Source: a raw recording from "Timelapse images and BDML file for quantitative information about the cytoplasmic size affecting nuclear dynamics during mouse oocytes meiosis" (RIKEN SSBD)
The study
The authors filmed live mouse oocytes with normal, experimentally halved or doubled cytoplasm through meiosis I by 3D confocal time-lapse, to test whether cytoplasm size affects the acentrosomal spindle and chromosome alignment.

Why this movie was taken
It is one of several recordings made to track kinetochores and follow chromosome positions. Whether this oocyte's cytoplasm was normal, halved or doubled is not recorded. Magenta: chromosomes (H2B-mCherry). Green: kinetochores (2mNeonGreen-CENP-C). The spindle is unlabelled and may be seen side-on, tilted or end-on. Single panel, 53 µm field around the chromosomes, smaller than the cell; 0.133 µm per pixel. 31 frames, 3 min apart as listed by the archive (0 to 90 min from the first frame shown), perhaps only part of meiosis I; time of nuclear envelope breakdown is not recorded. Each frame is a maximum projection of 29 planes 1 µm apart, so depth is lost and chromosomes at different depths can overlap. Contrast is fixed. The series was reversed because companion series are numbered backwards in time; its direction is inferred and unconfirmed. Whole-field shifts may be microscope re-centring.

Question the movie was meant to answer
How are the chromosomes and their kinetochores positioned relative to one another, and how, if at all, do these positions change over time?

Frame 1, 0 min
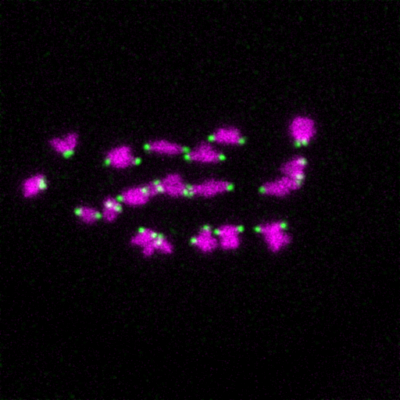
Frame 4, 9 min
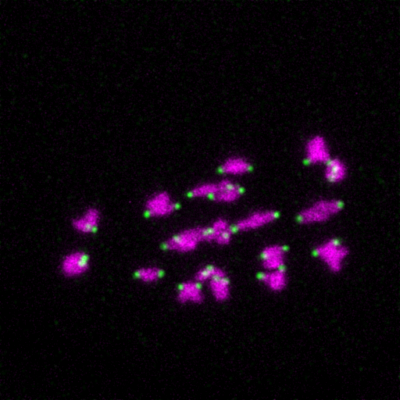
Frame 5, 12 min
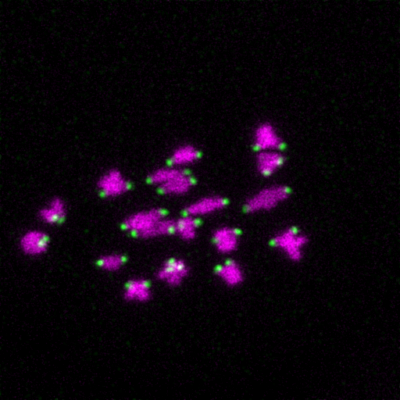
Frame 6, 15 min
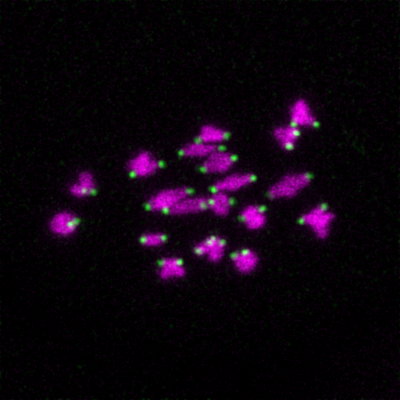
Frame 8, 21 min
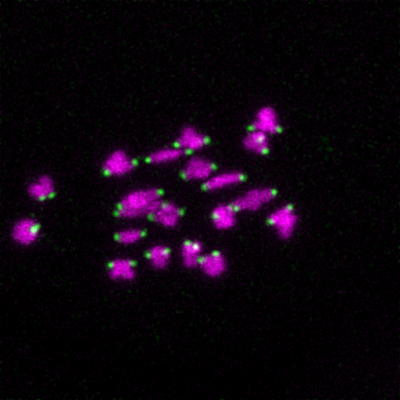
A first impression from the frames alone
The persistent outlier may sit behind a pole, where the same arm forces would hold it out. In every frame its CENP-C spots stay close together and face the array, while its chromatin points outward. It comes in only a few µm, remaining about 16–17 µm from the array centre late on as the others gather. If the near pole lies between it and the array, its kinetochores face that pole and arm pushing would drive it outward. If the pole lies beyond it, its kinetochores face the far pole and it is probably held laterally. The notes raise a lateral hold beyond the pole, but not this directional prediction: one ejection rule could explain both the compact bivalent's inward run and this one's stalling. The unlabelled spindle leaves it open.

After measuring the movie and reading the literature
A stray chromosome pair stays apart
In one mouse egg cell a stray chromosome pair stays apart for 90 minutes with its attachment points turned towards the others, but whether it lies behind a spindle end or is pushed outward cannot be told, and both comparable stray pairs in sister movies moved in with the same orientation.

What would decide this finding, a labelled pole and microtubules in 3D, is missing, and my own geometric substitute failed its control. The observation stands; its explanation is open.

Seen: one bivalent stays apart in 31 of 31 frames. It starts about 22 µm from the centre of the rest, comes in by about 5 µm, mainly between 36 and 63 min, and then stays near 17 µm. Its kinetochore signal lies on the array side, within 30 degrees of the array direction in every frame. The green extent is 1.36 µm (median), against 4.20 µm for other isolated bodies, so it is not visibly stretched between poles. It usually lies close to the axis of the stretched bivalents. Depth is lost, so its distance is a minimum.

Is it behind a pole? Its early distance exceeds the 13-16.5 µm half length of published control spindles, but this oocyte's cytoplasm size is unknown. I first took the crossing of two outliers' kinetochore directions, 14.9-18.9 µm out, as a sign of the near pole. The crossing is stable to threshold and jitter, but ordinary pairs also cross close to their own position (24 of 49 pairs cross ahead of both kinetochores; r = 0.82). It reflects kinetochores facing inward locally, not a pole. Facing inward is itself common at the edge. I put a position at or behind the pole at about 45%.

Do arm forces hold it out? Untested, and the indirect evidence is unfavourable. In L6 a far outlier faced the array within 30 degrees in 26 of 31 frames while it moved out to 21 µm and then in to about 15 µm; by eye it then rejoins. In L9 another did so in 10 of 10 frames while coming from 14.4 to 12.8 µm, and it looks merged by frame 19. So 0 of 2 comparable outliers stayed out. Whether those lay behind poles is unknown, so they do not refute a rule limited to chromosomes behind poles. They do show, in these two cases, that the orientation does not predict exclusion. All this depends on an inferred time direction.

Polar chromosomes behind the pole, and ejection towards the cortex, are already described in mitosis (PMC9101661; PMC5372006). What is left is one descriptive case in an oocyte. The source paper was unavailable and may plot it. I regard it as probably a late-congressing bivalent, a new case of a known kind; exclusion by arm ejection is about 8% likely.

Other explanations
1. Held out by arm ejection behind the pole (about 8%). For: orientation; ejection towards the cortex is reported in mitosis (PMC5372006). Against: it comes in by about 5 µm; 2 of 2 comparable sister outliers move in with the same orientation; mouse oocyte poles lack centrosomal asters (established knowledge).

2. Pole lies beyond it; laterally held or mono-oriented within the half spindle (about 27%). For: compatible with 16-17 µm late, and with a long spindle if cytoplasm is large. Against: 22 µm early exceeds half the published control length.

3. Poorly captured, facing microtubules without a force-bearing attachment (about 25%); can combine with either position. For: unstretched. Against: stable orientation for 90 min suggests some engagement.

4. Univalent or fragment (under 5%). Against: body size like others (about 500-600 px), and my eye count in frame 12 gives about 20 bodies including it.

Probabilities are judgements and overlap, since 3 concerns attachment and 1 is a subset of the behind-pole position.

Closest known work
Nearest: PMC9101661 (passages opened), review of polar chromosomes, often behind the pole, positioned by dynein, CENP-E and polar ejection. Same: location and forces. Differs: centrosomal mitosis. Left as new: only one descriptive case in an acentrosomal oocyte, with pole unlabelled.

PMC5372006 (passages opened): ejection acts in random directions, including towards the cortex; about 20% of laser-released arms moved there chromokinesin-dependently. Same: outward ejection. Differs: mitosis, surgery.

PMC13258745 (passages opened): human-cell chromosomes behind poles, pushed inward by actomyosin. Same: location. Differs: mechanism, cell type.

PMC5797964 (passages opened): mouse MI spindle lengths and misaligned chromosomes after HSET overexpression. Same: organism, stage. Differs: no kinetochore-facing analysis in the passages read.

PMC7253481 (passages opened): mouse oocyte spindle bipolarization; nothing on outliers in the passages read.

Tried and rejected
Crossing of kinetochore directions as a pole marker: rejected after the control with ordinary pairs. Orientation as a pole marker: rejected. Of the 17 other measurements beyond 14 µm, all face inward, but most are the upper outlier, so this is not 17 independent bodies. 'Hardly moves': qualified, about 5 µm. Upper outlier as a counterexample to the arm rule: withdrawn. Its distance falls from 18-20 to about 16 µm by frame 12 and it touches a neighbour by frames 13-18, but I did not track its identity afterwards. L6 spindle axis: too poorly defined to place its outlier relative to a pole. L16: selection switched bodies. Wrong automatic picks in L6 and L9 were replaced by pinned positions; L6 after frame 34 and L9 after frame 14 were not pinned.

